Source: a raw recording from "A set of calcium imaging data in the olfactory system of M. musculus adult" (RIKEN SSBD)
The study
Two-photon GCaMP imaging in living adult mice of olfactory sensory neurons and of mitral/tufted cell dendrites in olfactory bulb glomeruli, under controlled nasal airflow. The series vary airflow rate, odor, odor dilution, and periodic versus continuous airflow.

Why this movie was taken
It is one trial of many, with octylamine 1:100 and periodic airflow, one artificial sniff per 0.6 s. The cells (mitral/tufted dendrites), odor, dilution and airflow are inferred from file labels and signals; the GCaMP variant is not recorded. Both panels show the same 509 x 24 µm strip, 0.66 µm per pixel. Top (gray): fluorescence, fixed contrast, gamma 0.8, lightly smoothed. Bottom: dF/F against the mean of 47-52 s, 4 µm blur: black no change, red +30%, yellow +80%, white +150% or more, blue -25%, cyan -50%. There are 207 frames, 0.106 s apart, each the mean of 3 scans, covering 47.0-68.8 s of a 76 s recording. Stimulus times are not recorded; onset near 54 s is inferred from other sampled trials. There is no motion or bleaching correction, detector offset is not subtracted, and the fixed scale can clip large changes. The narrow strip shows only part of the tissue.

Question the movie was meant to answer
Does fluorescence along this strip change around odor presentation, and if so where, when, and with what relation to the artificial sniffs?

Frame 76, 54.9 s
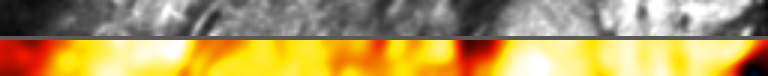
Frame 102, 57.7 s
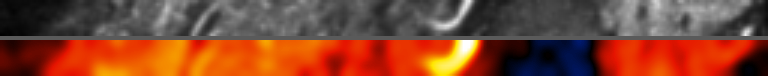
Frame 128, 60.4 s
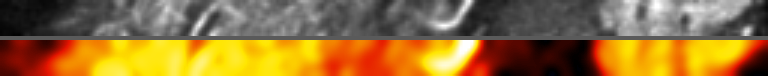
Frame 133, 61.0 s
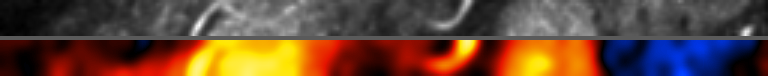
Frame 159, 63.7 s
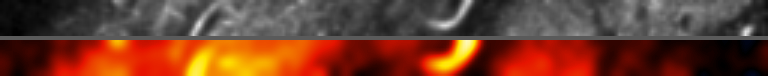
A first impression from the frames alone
One zone responds to octylamine onset for about one sniff, stays near baseline during odor, fires at odor end, then answers airflow about twice as strongly as before. Seen: dF/F reaches about 125% at 54.9 s and is at baseline by 55.9 s. It then makes only small swings while glomeruli on both sides pulse near 100%. At 60.8-60.9 s it jumps to about 65% as its neighbour falls below average, and it repeats 40-55% sniff peaks to the end. Established: periglomerular and short-axon inhibition, presynaptic inhibition and sensory adaptation can truncate odor responses, and odors can suppress sensory neurons. Inference: octylamine may excite this zone's input once and then block its airflow drive, through receptor-level block or desensitization, or lateral inhibition. Loss at the input would leave airflow able to drive it as soon as odor clears. The doubled response afterwards suggests rebound or sensitization on top of simple release. The opposite changes across one sharp border argue against a shared focus shift.

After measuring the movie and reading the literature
One glomerulus answers a smell's start and end
In a single mouse trial, one of five measured areas of the smell centre lit up for about one artificial sniff when octylamine arrived, stayed near its resting level for about 5 seconds while the other four kept pulsing strongly, and lit up again as the odor response ended; overloaded, very sensitive nose cells, already described for other odors, would explain this but were not tested here.

Untested first: this is one trial. Repeats, blanks, dilutions, valve and airflow records and terminal imaging were not available, so the time course is seen and every cause is inferred.

A glomerulus collects the axons of one receptor type and passes their signal to mitral/tufted dendrites. I measured five areas of the strip. Before odor all five pulse weakly at the 0.60 s artificial sniff. At odor onset all five rise. One of the five, a textured and sharply bounded zone at x 510-590, reaches dF/F 1.28 at 54.94 s and is at baseline by 55.78 s. During the next 7 sniff cycles its median peak is 0.13; the other four areas give 0.57-0.96. At 60.86 s the zone jumps to 0.68 as its right neighbour falls, later reaching -0.31. All 13 complete cycles from then on exceed the largest pre-odor peak.

Tissue shift is at most 0.3 um in the zone and its neighbour, the zone is not clipped, and the gray panel agrees. Averaging three scans and blurring by 4 um can soften edges but cannot make a 5 s silence.

Several measurements go against the first reading. The silent-period swings are 0.79 of the pre-odor ones, and 2 of 7 peaks exceed the pre-odor maximum. Part is spill-over from neighbours, but own airflow drive remains at 0.16-0.58 of normal by point estimate: reduced with 5 of 5 spill-over references, abolished only if the right neighbour is the reference. Later swings are 1.62 times the earlier ones, not twice, and area A (1.97) and the neighbour (1.36) increase too, while B (1.14) and C (0.91) hardly change.

The best explanation is depolarization block of very sensitive sensory neurons: a burst, silence in strong odor, a second burst as it thins out. The nearest known work, PMC11633753, reports this in mitral/tufted dendrites for other odors, finds the rapid adaptation in sensory terminals and models it. Remaining airflow drive, no clear drop below baseline and an immediate rebound fit it less well. I put it at 0.5, and inhibition by neighbours, which stop about 0.15 s before the offset burst, at 0.28.

What is left as new is small: octylamine, a sniff-by-sniff view, and partial loss followed by enlargement of airflow-locked pulses in one glomerulus, with residual odor not excluded. The probable source paper (Iwata et al. 2017, inferred) could not be read and may plot this series. A dilution series in this field with terminal imaging would decide: under depolarization block, dilute octylamine should give a sustained response here, and the terminals should fall silent in strong odor.

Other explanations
1. Lateral or feed-forward inhibition from active neighbours, released when they stop. For: silence coincides with the neighbours' activity and the offset burst follows R's fall by about 0.15 s (0.35 crossings 60.585 and 60.729 s); partial rather than complete loss of airflow drive fits graded inhibition; PMC11908152 models non-monotonic high-affinity M/T glomeruli this way. Against: PMC8059884 finds suppressed M/T signals nearly always accompanied by suppressed glutamate; PMC11633753 finds the adaptation in terminals. Both are other experiments. Untested here. About 0.28. 
2. Receptor desensitization or inverse agonism without spike block: explains reduced drive, needs a separate account of the offset burst. Untested. About 0.15. 
3. Artefact (focus, motion, clipping, display): about 0.02. Other: about 0.05. 
Separate question, the later larger pulses: residual odor, airflow change or true rebound cannot be told apart. Means rise in 5 of 5 areas, which favours a shared cause; swings rise by more than 1.3x in only 3 of 5 (Z, A, R), which speaks against a simple uniform one. Octylamine lingering is an inference without measurement. 
Spill-over explains an unknown share of the silent-period pulses but not the two bursts.

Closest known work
Nearest, PMC11633753 (opened): same - the most sensitive glomerulus, in M/T dendrites, bursts briefly to strong odor, falls to or below baseline and rebounds; rapid adaptation also in sensory terminals; depolarization-block model. Differs - ethyl tiglate and hexyl acetate; delayed rebound; many mice and concentrations. Left as new here: octylamine, sniff-by-sniff view under artificial airflow, partial loss of airflow drive, and the larger sniff-locked pulses afterwards, all in one trial. 
PMC8059884 (opened): high concentration makes glutamate input to M/T dendrites adapt, the most sensitive glomerulus more so; glutamate sensor, no on-silent-off case in the passages read. 
PMC11908152 (opened): non-monotonic M/T glomeruli, commoner at high affinity; attributed to inhibition, described as not rapid adaptation. 
PMC12506969 (opened): airflow activates the bulb; not this time course. 
PMC7335155 (opened): antagonism in sensory neurons for mixtures; not single-odor on-off. 
PMC3578271 (abstract only): juxtaglomerular cells coding odor onset and offset; other cells.

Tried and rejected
Focus shift or drift: rejected for Z, R and B by registration; Z's own texture correlation falls to 0.74 during odor, so texture alone is weaker evidence there. Clipping: rejected (Z 0%, R 0.4%). 
Display, averaging and excerpting: each frame is the mean of 3 scans and dF/F has a 4 um blur; these smear edges and fast onsets, and mix neighbours a few um across the border, but cannot make a 5 s silence or opposite changes across a border in a zone about 53 um wide. The 47-52 s baseline sets the dF/F scale; the gray panel shows the same time course. The excerpt ends at 68.8 s, so return to the pre-odor state cannot be judged, and the strip hides glomeruli outside it. 
'Airflow drive abolished': excluded with 4 of 5 references. 'Doubled, in this zone specifically': rejected, 1.62x, with A 1.97x and R 1.36x. 
My first version said the later enhancement was shared; swings rise by more than 1.3x in only 3 of 5 areas, so this is narrowed. Absolute phases depend on the fitted sniff frequency (1.657 in odor, 1.671 before), so only relative lags are used. Shifting the own-drive template lowers its weight: to 0.07 or less for R at every shift tried and for corner likewise; for R the unshifted 0.16 is barely above that. Failed scripts redone: checks.

